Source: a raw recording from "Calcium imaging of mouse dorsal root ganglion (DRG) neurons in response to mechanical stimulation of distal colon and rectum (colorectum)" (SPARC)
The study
The authors image DRG neurons in an ex vivo preparation with ganglia still connected to the colorectum, applying mechanical stimuli (distension, mucosal shear) and then chemicals, to characterize colorectal afferents and locate them in thoracolumbar and lumbosacral ganglia.

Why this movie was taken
It is one of many recordings across mice, ganglia and stimuli, not chosen for what it shows. S1 ganglion, male, 20.8 weeks, zymosan group. Stimulus, from the file name: fluid flow along the colorectal lining (shear; 20-30 ml/min in the record); onset times not recorded. VGLUT2 sensory neurons express GCaMP6f (brighter when calcium rises); only a small share of a ganglion's neurons serve the colon. Widefield; 175 frames, 0 to 34.8 s, one in 12 of 2100 kept, so brief events can be missed. Scale not recorded; the record's pixel size and frame rate do not fit this file. Top: fluorescence as deposited, reduced. Bottom: same field aligned, each spot's rise over baseline relative to its surroundings (black none, white 6%), lightly smoothed; it hides field-wide changes, and movement, focus shifts or debris can light it up. Rings or crescents during shifts are probably dust.

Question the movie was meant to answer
Do any neurons in this ganglion change calcium during the recording with mucosal shear, and if so where and when?

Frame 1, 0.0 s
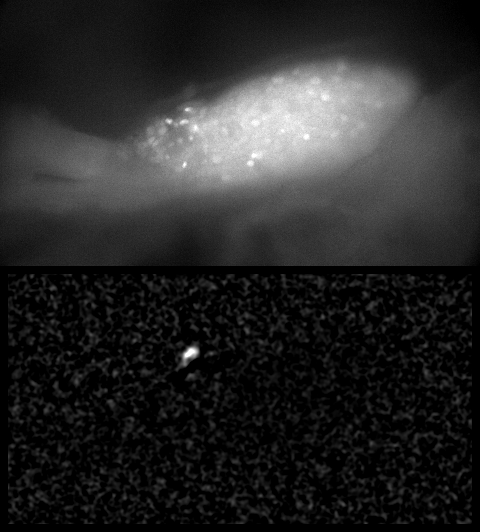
The sacral ganglion holds the cell bodies of sensory neurons, each sending one branch to the periphery and another to the spinal cord. Most S1 neurons serve skin, muscle or other pelvic organs; colorectal afferents, known from other work to reach sacral ganglia mainly through the pelvic nerve, are a minority. When flow deforms the lining, mechanically gated channels in a sensitive ending can trigger spikes. Spikes that invade the soma open voltage-gated calcium channels, and GCaMP6f brightens quickly, then fades over roughly a second or so as calcium is cleared. The experiment asks which somata do this under shear; zymosan, which can inflame the colon and sensitize afferents, may alter that number.

Now the ganglion appears mostly quiet. Scattered round somata stand out over diffuse fluorescence, and a cluster of small bright ones sits at the tapered end where it joins the nerve or root. Their steady brightness could reflect high expression, resting calcium or poor health, so it is not evidence of firing. One spot is already above baseline, at or just outside the margin beside that cluster. Its tailed shape, dark flank and position make shifting loose tissue or debris at least as likely as an active neuron; a calcium transient should fade in place.

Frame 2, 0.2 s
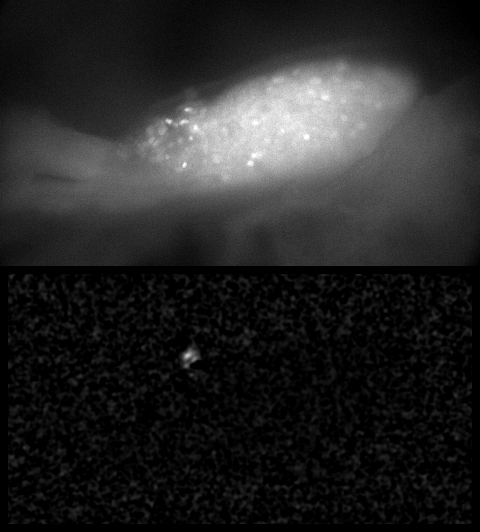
The ganglion's neurons stay quiet over this fifth of a second, and the one active-looking site now looks more like moving tissue than a firing cell. A soma holding a calcium transient keeps its outline while GCaMP6f dims, because the indicator fills a cell body that does not move. Here the signal beside the tapered-end cluster dims but also breaks into two or three streaks, spreads slightly toward the nerve end, and its dark flank changes shape, as when a strand of connective tissue or a loose fragment swings at the margin. Bath or colonic flow could be tugging it, though that is a guess. A neuron fading beneath such a strand is not excluded.

No other soma rises above background flicker, including the bright clustered ones, so there is no sign yet of a shear response; whether flow has started is unknown.

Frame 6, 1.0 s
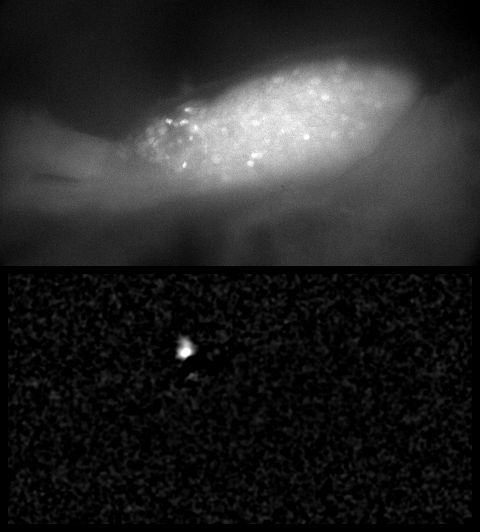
The loose tissue at the ganglion's edge swings back outward, and no neuron has yet joined in. The signal beside the tapered-end cluster reaches its weakest and most broken state at about 0.4 s, then builds steadily to a compact, bright patch by 1.0 s. A burst of spikes could also load a soma with calcium over 0.6 s, but it would not move fluorescence from place to place. Here the patch shifts away from the ganglion while a dark zone widens on its inner side, and a faint tuft now projects beyond the margin where a lower bump lay before. Gain on one side paired with loss on the other fits a fluorescent flap or strand changing position, possibly back and forth with bath flow or tissue movement.

The round somata, including the bright cluster beside it, stay within background flicker. Colorectal afferents here are therefore either silent, firing too little to detect, or not yet stimulated.

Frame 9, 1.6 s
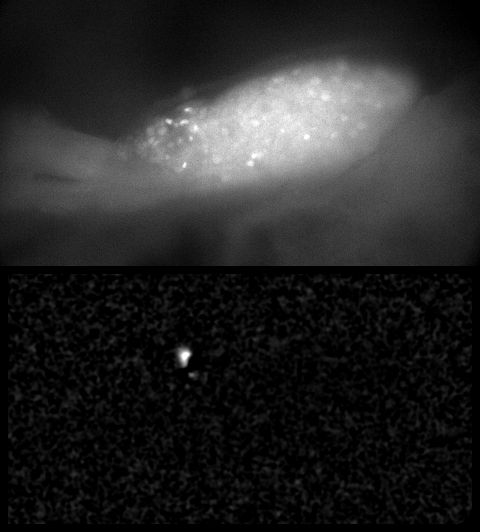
The loose tissue at the ganglion's edge now swings back in, while the neurons stay quiet. The flap barely moves until about 1.2 s, then by 1.6 s its patch shrinks and slides toward the ganglion, the dark zone on its inner side narrows, and the tuft settles back to a low bump on the margin. A soma clearing calcium would dim without travelling, so this reversal strengthens the reading of a tethered strand moving to and fro rather than a firing cell. With no heartbeat or breathing in an excised preparation, pulsing bath or colonic perfusion is a plausible driver, but one swing does not establish a rhythm.

A faint spot just inside the margin persists and shifts slightly alongside the flap. It lies on the outer edge of a steadily bright marginal soma, which the flap does not reach, so it is probably that soma being nudged slightly rather than firing, though a weak response there cannot be ruled out. Elsewhere no soma rises above flicker, so there is still no identifiable shear response.

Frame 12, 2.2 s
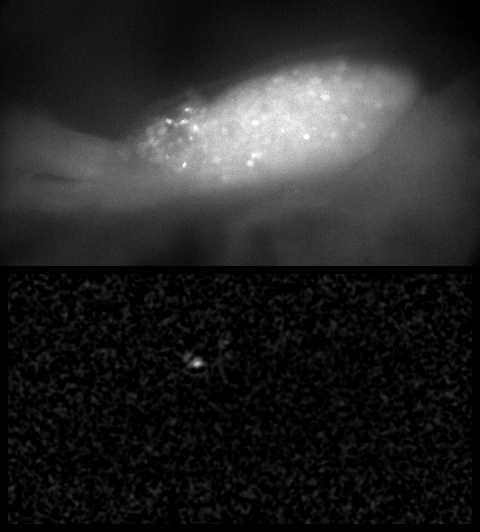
The loose tissue at the margin keeps swinging in toward the ganglion, and still no neuron responds. Its patch loses strength between 1.6 and 1.8 s, splits into two slanting streaks by 2.0 s, and by 2.2 s the outer streak has faded while the inner one sharpens, nearer the ganglion body. A soma clearing calcium would dim as one rounded shape; fluorescence that divides and transfers inward fits a strand folding as it moves. The strand was last this broken at about 0.4 s, so a to-and-fro cycle of roughly 1.6 to 1.8 s is possible, perhaps driven by pulsing perfusion, but one return cannot establish a rhythm.

The faint spot just inside the margin disappears by 2.0 s, leaving a dark zone there, although the strand is still about two soma widths away. That favours the bright marginal soma settling back with the strand over either covering or a weak calcium response, without excluding the latter. The clustered somata and the rest of the ganglion stay within flicker.

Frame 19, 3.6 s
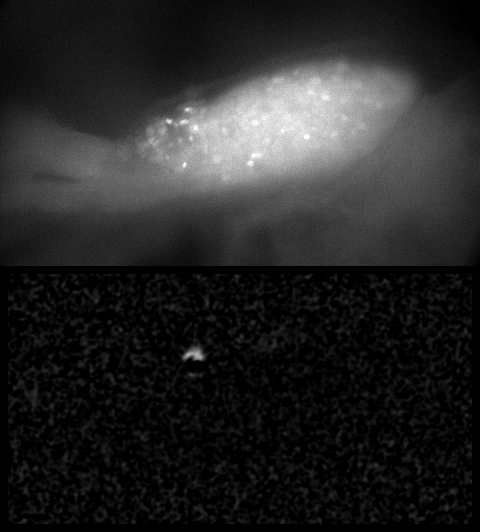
The loose tissue at the margin finishes its inward swing and heads back out, while the ganglion's neurons remain quiet. Its outer streak is gone by 2.6 s, leaving one compact spot that sharpens at 2.8 s. That spot alone could pass for a soma filling with calcium, but by 3.2 s it has spread into an arc, and by 3.6 s the arc has moved outward, leaving a broad dark zone behind it. A firing neuron would brighten within a fixed outline, so a folded strand is still the better reading, although dust shifting relative to the aligned tissue could also make such a crescent.

The faint signal on the edge of the bright marginal soma returns as the strand moves out, again favouring a small shared movement over firing. The strand was last well outward near 1.0 to 1.2 s, so the cycle of 1.6 to 1.8 s I suggested looks too short, and the motion may be irregular. No soma elsewhere rises above flicker, so there is still no detectable shear response.

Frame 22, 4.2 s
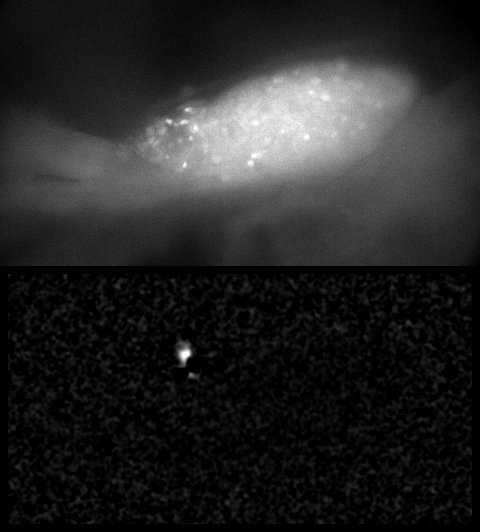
The loose tissue at the ganglion's edge completes its outward swing, and still no neuron responds. Its arc breaks into two lobes at 3.8 s. By 4.0 s the lobe away from the nerve end has faded and the other has become a compact, bright patch, which changes little by 4.2 s. This brightening resembles a soma loading with calcium, but the patch has shifted toward the nerve end, the dark zone reshapes beside it, and a faint rounded tuft again projects beyond the margin, as at 1.0 s. A strand returning to an earlier position explains all three; a fixed cell body does not.

The two outward positions are about 3 s apart, so any cycle is probably nearer that length, though one repeat could be chance. The faint spot on the marginal soma's edge persists while the strand is out, consistent with the two moving together. The clustered somata and the rest of the ganglion stay within flicker, so a shear response remains undetected.

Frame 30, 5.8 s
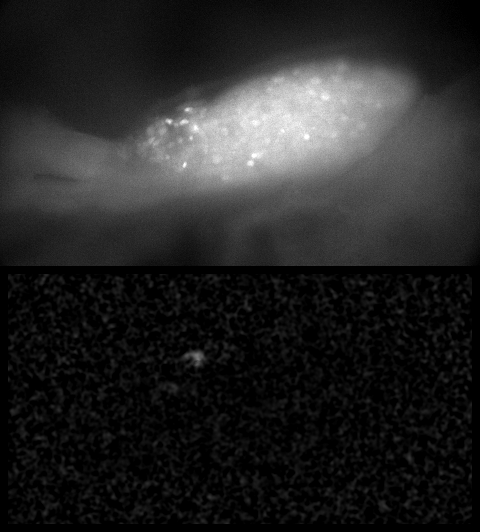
The whole ganglion shifts slightly as the loose strand weakens, and no neuron yet gives a convincing calcium response. The strand sways on its own at first, dimming and bending at 4.4 s and recovering by 4.8 s. It then divides into streaks by 5.2 s and becomes a faint, broad arc by 5.8 s, displaced along the margin away from the nerve end, while its dark flank and outer tuft fade. Between 5.2 and 5.8 s the ganglion body and its tapered end jolt together by about a tenth of a soma's width, so this is a nudge to the preparation rather than a tilt of one end. What caused it is not recorded.

A second, weaker site is new: at 5.0 s a thin crescent rises along the edge of a bright clustered soma, then blurs to a faint smudge by 5.8 s. A spiking soma would fill as a rounded body, so a small displacement of the bright cell fits better, though a weak response beneath remains possible. The spot on the marginal soma's edge also fades by 5.8 s. The rest of the ganglion stays within flicker.

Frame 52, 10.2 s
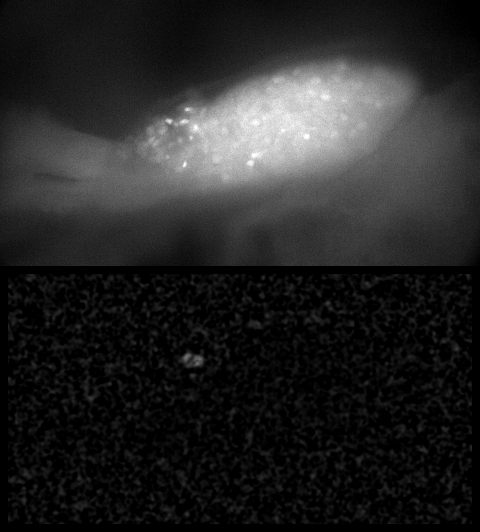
The loose strand at the ganglion's edge rests inward and then makes a fresh outward swing, and no neuron responds around it. By 6.6 s the broad arc has gathered into a small, bright patch that stays compact until 8.0 s, the most soma-like behaviour so far. By 8.8 s, however, it is a faint broken ring, at 9.0 s it is compact again, and at 9.4 s it spreads into lobes. By 9.6 to 9.8 s it stands well outward and about three times stronger, with a wide dark zone on its inner side and the marginal soma's edge signal returning. By 10.2 s it has weakened to two lobes with a dark gap. Decaying calcium would dim a cell body without moving or remodelling its outline, so a strand folding, or tilting through focus, remains more likely; a cell hidden beneath it is still possible.

The roughly 3 s cycle gains little support: the previous full outward position was near 4 s, more than 5 s earlier.

The smudge among the clustered somata is gone by 6.6 s. Its earlier crescent shape favours a brief shift, although a small calcium response would also fade this quickly. Other somata stay within flicker, so no shear response is established.

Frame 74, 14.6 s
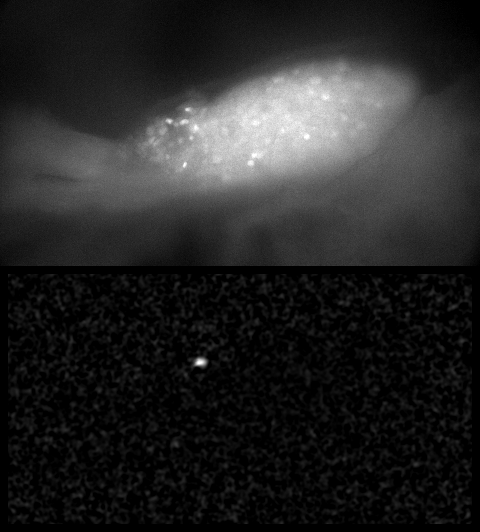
A neuron inside the ganglion body gives the first soma-like calcium rise of the recording. A small, round GCaMP6f signal appears at 13.6 s near the margin opposite the loose strand, beside a pair of bright somata on the side away from the nerve end. It peaks at about 13.8 s, roughly 2% above its surroundings, and is lost by 14.4 s. A few spikes loading one cell body would brighten and fade in place like this, within about a second. The rise is small, no shift of the ganglion accompanies it, and without a flow onset it cannot be called a shear response.

The loose strand meanwhile unfolds and gathers again. Its two lobes give way to a bright arc around a dark centre by 11.0 s and weak streaks by 11.6 s. A compact patch is back by 11.8 s and stays almost in place through 14.6 s, dimming and spreading at 13.8 s before recovering. Brightness that falls and returns in place is what a repeatedly bursting soma would show, so a neuron beneath the strand remains possible. However, the patch grows a tail at 13.2 s, and a fold moving in and out of focus explains that better. More than 2 s in the compact form does not fit the roughly 3 s cycle I proposed, so I would drop it.

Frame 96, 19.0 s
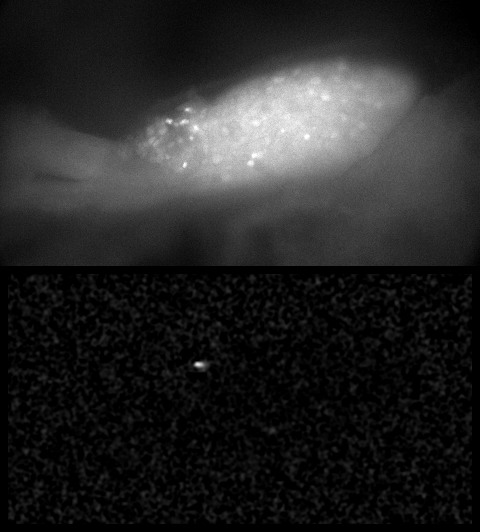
The neuron that brightened at about 13.8 s now fires a longer bout, the clearest soma response so far. Its GCaMP6f signal rises again to a small peak at 15.4 s, sags near 16.0 s without returning fully to baseline, and steps up through 16.2 to 16.8 s. It peaks at 17.2 to 17.4 s at about 4% above its surroundings, stays high to 18.6 s and is nearly gone by 19.2 s, just past this interval's end. In earlier recordings from such ganglia, soma GCaMP6f recovers within 1 to 2 s and transients summate when spikes come faster than about one every 2 s (PMC6513768), so repeated spikes fit this staircase and its decay. The signal stays round and fixed with no dark flank, and neither the focus of the ganglion nor its position changes, so calcium is a better reading than movement. Without the flow onset I cannot attribute it to shear.

The strand meanwhile hooks at 16.0 s, breaks at 17.6 s, then regathers and flattens by 19.0 s. The neuron is bright while the strand is broken and also when it is compact, so the strand's movement does not explain it.

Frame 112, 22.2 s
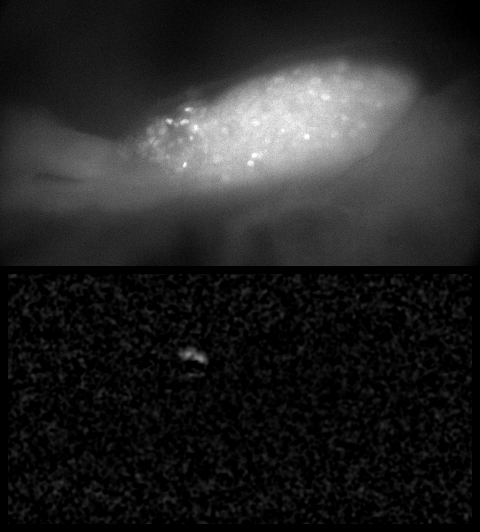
The candidate neuron in the ganglion body falls silent. Its faint GCaMP6f signal, just visible at 19.0 s, is lost in flicker by 19.6 s and does not return through 22.2 s. Calcium cleared after a short bout of spikes would end this way, within about a second. Whether that bout was spontaneous or driven by flow remains unknown, and a brief burst between kept frames could be missed.

The loose strand at the opposite margin stays compact from 19.0 to 21.6 s with only small changes of outline, then within 0.6 s spreads outward into a dimmer, two-lobed arc. A dark gap opens on its inner side, with a faint streak beyond. No fixed soma could jump like this, so tissue displacement is the best reading, although dust can make a similar broken ring when the tissue shifts. The candidate neuron does not reappear during this jump, which weakly favours its earlier signal being calcium rather than movement.

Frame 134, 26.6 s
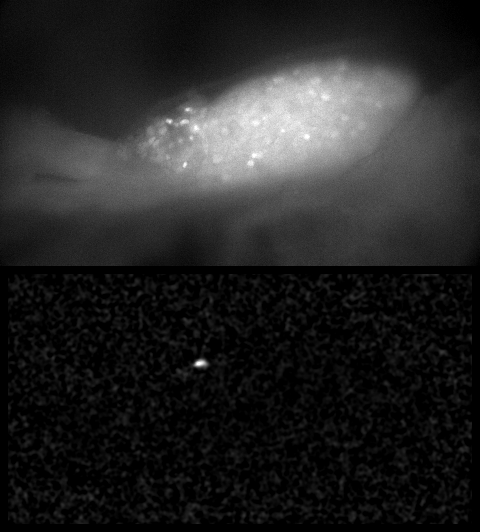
The loose strand at the ganglion's edge makes two more outward excursions and then gathers into its compact form, while the ganglion's neurons stay quiet. Its two-lobed arc contracts to a compact patch by 22.8 s, dissolves into weak, slanting streaks at 23.0 s, and swings out again as a bright arc from 23.2 to 23.6 s, with a dark inner gap. By 24.0 s the signal has contracted into one small, bright patch closer to the ganglion.

The patch then holds nearly the same place through 26.6 s, dimming into a slanted sliver at 25.8 s before brightening again. Repeated spike bursts in a soma there could raise and lower GCaMP6f like this, but the inward jump and changing outline still favour a fold moving through focus. Long compact spells interrupted by brief spreading suggest the tissue has a preferred resting position and is displaced irregularly, perhaps by flow or tension on the nerve.

The candidate neuron near the opposite margin remains silent, so its bout has not recurred in the kept frames, and no shear response is established.

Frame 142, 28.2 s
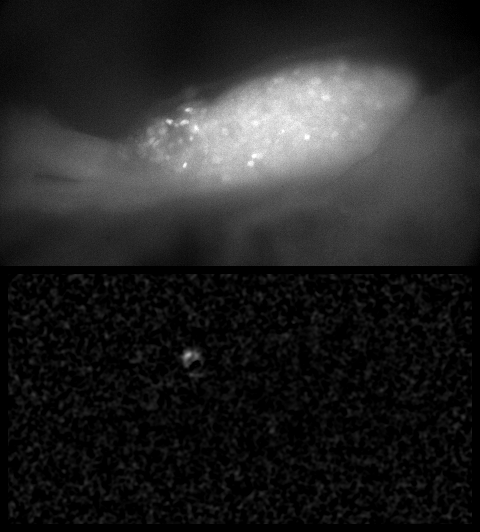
The candidate neuron in the ganglion body probably fires again, just as the whole ganglion shifts. Its GCaMP6f signal returns to the same place from about 27.4 s and is still present at 28.2 s, at 1 to 1.5% above its surroundings, about a third of the earlier peak. At 27.4 s the ganglion body and tapered end also move together by about a twentieth of a soma's width. That coincidence leaves a movement artefact possible, although a uniform slight shift should not brighten one dim spot without a dark flank. The shift could come from flow, contraction or a knock to the preparation; the movie does not say which.

The loose strand leaves its compact resting form at the same time. It holds steady to 27.0 s and by 27.2 s is a dim, broader patch displaced outward. It becomes a broken ring at 27.4 to 27.6 s, is briefly compact at 27.8 s, then is an arc around a dark notch by 28.2 s, with a faint streak on its inner side. Calcium clearance could dim a soma this fast, but would not move it or hollow it out. The arrangement resembles that at 22.2 s, so the tissue may be switching between two favoured positions, although dust displaced relative to the aligned tissue could repeat this pattern too.

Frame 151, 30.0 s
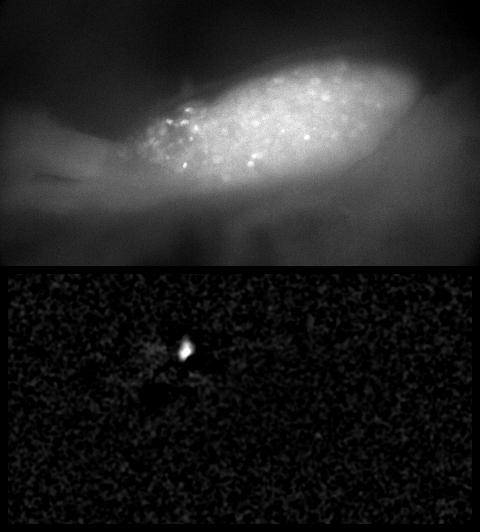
The candidate neuron falls silent again while the loose strand swings farther out, and no other neuron clearly fires. Its faint signal lasts to 28.4 s and is gone by 28.8 s, although the ganglion keeps its new position. A displacement would have left the signal in place, so this favours a second, weak calcium rise, which stays tentative because it is so small.

The strand breaks into weak streaks by 28.4 s, re-forms as an arc around a dark gap by 29.2 s, then gathers and brightens as it moves outward. By 30.0 s it is among the brightest it has been, with a tuft projecting past the margin and a wide dark zone on its inner side.

At 30.0 s the outer clustered somata also darken by about 4% while a faint haze brightens the tissue just outside the margin. The tapered end does not move relative to the rest of the ganglion, but its cells lose a little sharpness. Firing neurons would brighten as separate round bodies, so something passing through the light path, or a momentary local change of focus, fits better than calcium or a pull on the nerve.

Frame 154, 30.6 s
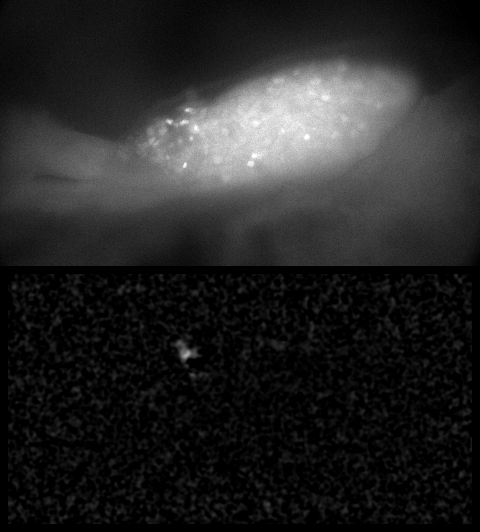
The disturbance over the tapered end passes and the loose strand collapses from its outward position, again without any neuron convincingly firing. The outer haze and the darkening of the clustered somata are weak by 30.2 s and gone by 30.4 s. Such a brief, fully reversible change fits material crossing the light path or a momentary focus change better than flow switching on, which should last. The ganglion itself stays where it was.

The strand holds its bright, outward form through 30.4 s, pinching slightly into two parts, then within 0.2 s loses most of its signal and spreads into a three-armed shape. Calcium clearance in a large sensory soma would usually be slower, and it would not make the fluorescence branch, so refolding or loss of focus is more likely.

A small spot stands out at 30.4 and 30.6 s on the edge of the bright marginal soma. This site has lit up before when the strand was outward, so slight shared movement is its likeliest cause, though a weak response there is possible. The candidate neuron stays silent.

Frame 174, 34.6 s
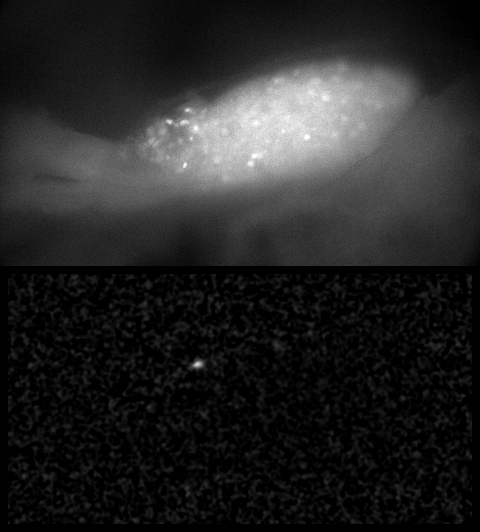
The loose strand at the ganglion's edge swings in and out twice more, and no neuron gives a convincing calcium response. The strand is compact at 31.2 s, shrinks to a weak patch nearer the ganglion by 32.0 s, and stands farther out and very bright at 32.6 to 33.2 s. It dims and draws in by 33.6 s, moves out again as a weaker hook at 34.0 to 34.2 s, and is a small inner spot by 34.6 s. The spot on the marginal soma's edge accompanies the outward positions and is missing at 32.0 and 34.6 s, when the strand is in. That coupling strengthens shared movement over independent firing.

A thin smear among the clustered somata strengthens at 32.6 to 33.2 s but lingers to 34.6 s, whether the strand is out or in. It is only about 1% above its surroundings and does not fill a round soma, so a slow drift of position or focus is likelier than firing, though a small response there cannot be excluded.

The candidate neuron stays silent. Its bout from 13.6 to about 19.2 s, with a weaker rise near 28 s, remains the only plausible soma activity in the frames so far, and without a flow onset it cannot be called a shear response.

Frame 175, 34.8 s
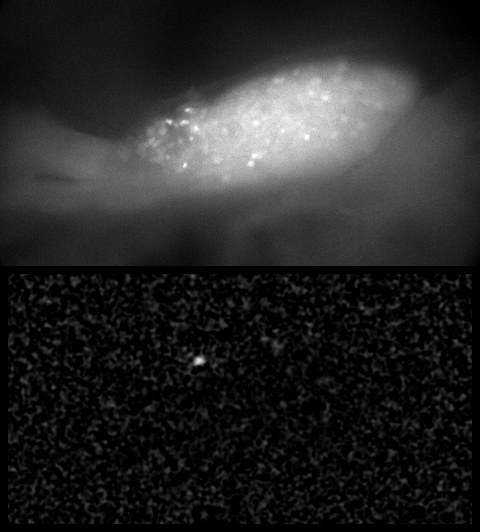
The loose strand at the ganglion's edge starts outward again as the recording ends, and no neuron clearly responds. Within 0.2 s its small patch brightens, rounds up and shifts slightly away from the ganglion, losing the tail it had at 34.6 s. Calcium entry could brighten a soma this fast, but the shift continues the strand's irregular swaying.

A faint smudge lies over somata on the strand's side of the ganglion, farther from the nerve end. It was barely visible at 34.6 s, and background flicker is stronger in this last frame, so it does not count as a response. The earlier candidate neuron stays silent.

Over the whole recording, the only convincing activity is that neuron's bout: a first rise at 13.6 to 14.2 s, a longer one from 15.0 to about 19.2 s, and probably a weak return at 27.4 to 28.4 s. It could be spontaneous, and without a flow onset it cannot be tied to shear. Any other S1 colorectal afferents in view were probably silent, weakly active, out of focus or missed between kept frames, so this does not show that the ganglion lacks shear-sensitive neurons.

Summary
Sensory neurons in the S1 ganglion carry signals from pelvic organs, skin and muscle to the spinal cord. When flow deforms the colorectal lining, sensitive endings can fire. Spikes that reach the soma admit calcium, and GCaMP6f brightens. Over 34.8 s nearly all visible somata stayed within flicker, including the steadily bright cluster at the tapered end.

The strongest signal lay just outside the margin beside that cluster. It was tailed at 0.0 s, split and displaced by 2.2 s, far outward at 9.6 s, compact around 11.8 to 14.6 s, and an arc around a dark notch at 28.2 s. These changes of place and outline fit loose tissue swaying or moving through focus, though dust or a neuron beneath is not excluded. The whole ganglion shifted slightly near 5.4 and 27.4 s, and something briefly disturbed the view of the tapered end at 30.0 s.

One small round soma near the opposite margin brightened at 13.6 to 14.2 s and again from 15.0 s, peaked at about 4% at 17.2 to 17.4 s, and was lost by about 19.4 s. It probably returned weakly at 27.4 to 28.4 s.

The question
The movie answers this partly. One neuron very probably changed calcium, in the ganglion body near the margin opposite the loose strand, between 13.6 and 19.2 s. Its signal held its place, stayed round, built in steps and decayed within about a second, while the ganglion neither moved nor lost focus. The return near 28 s is less certain because the ganglion shifted as it began, but it faded while the ganglion kept its new position.

The strongest signal, beside the tapered-end cluster, is better read as movement, as the frames at 2.2 and 28.2 s show. No response can be tied to shear, because flow onset is unknown. Brief events between kept frames, field-wide changes and out-of-focus neurons could be missed, so other shear-sensitive neurons are not ruled out.

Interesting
The active neuron also brightens, for a second or two at irregular times, in three other recordings of this ganglion: one with shear and two probably with distension. I am fairly confident that it fires, but not that flow drives it. An earlier study found no S1 afferents that answered both distension and shear (PMC6513768), so spontaneous firing, perhaps raised by zymosan, is my guess. Repeated trials with logged flow, and a recording with no stimulus, would test this.

Another soma, on the same side but nearer the tapered end, rises by up to 4 to 5% in both probable distension recordings and stays within noise here. It could be a stretch-sensitive afferent that ignores shear. My confidence is moderate; a pressure record aligned to the frames would settle it.

The strand sways over a similar range in all three of those recordings, so mucosal flow is not needed to move it. Bath perfusion or colonic contraction could. Stopping the bath flow, or blocking smooth muscle contraction, would separate these.

The clustered somata at the tapered end are steadily bright without convincing transients. They could be stressed, calcium-loaded, strongly expressing, or simply nearer focus. High-potassium depolarization, a viability dye and a calcium-insensitive reference fluorophore would help distinguish these.

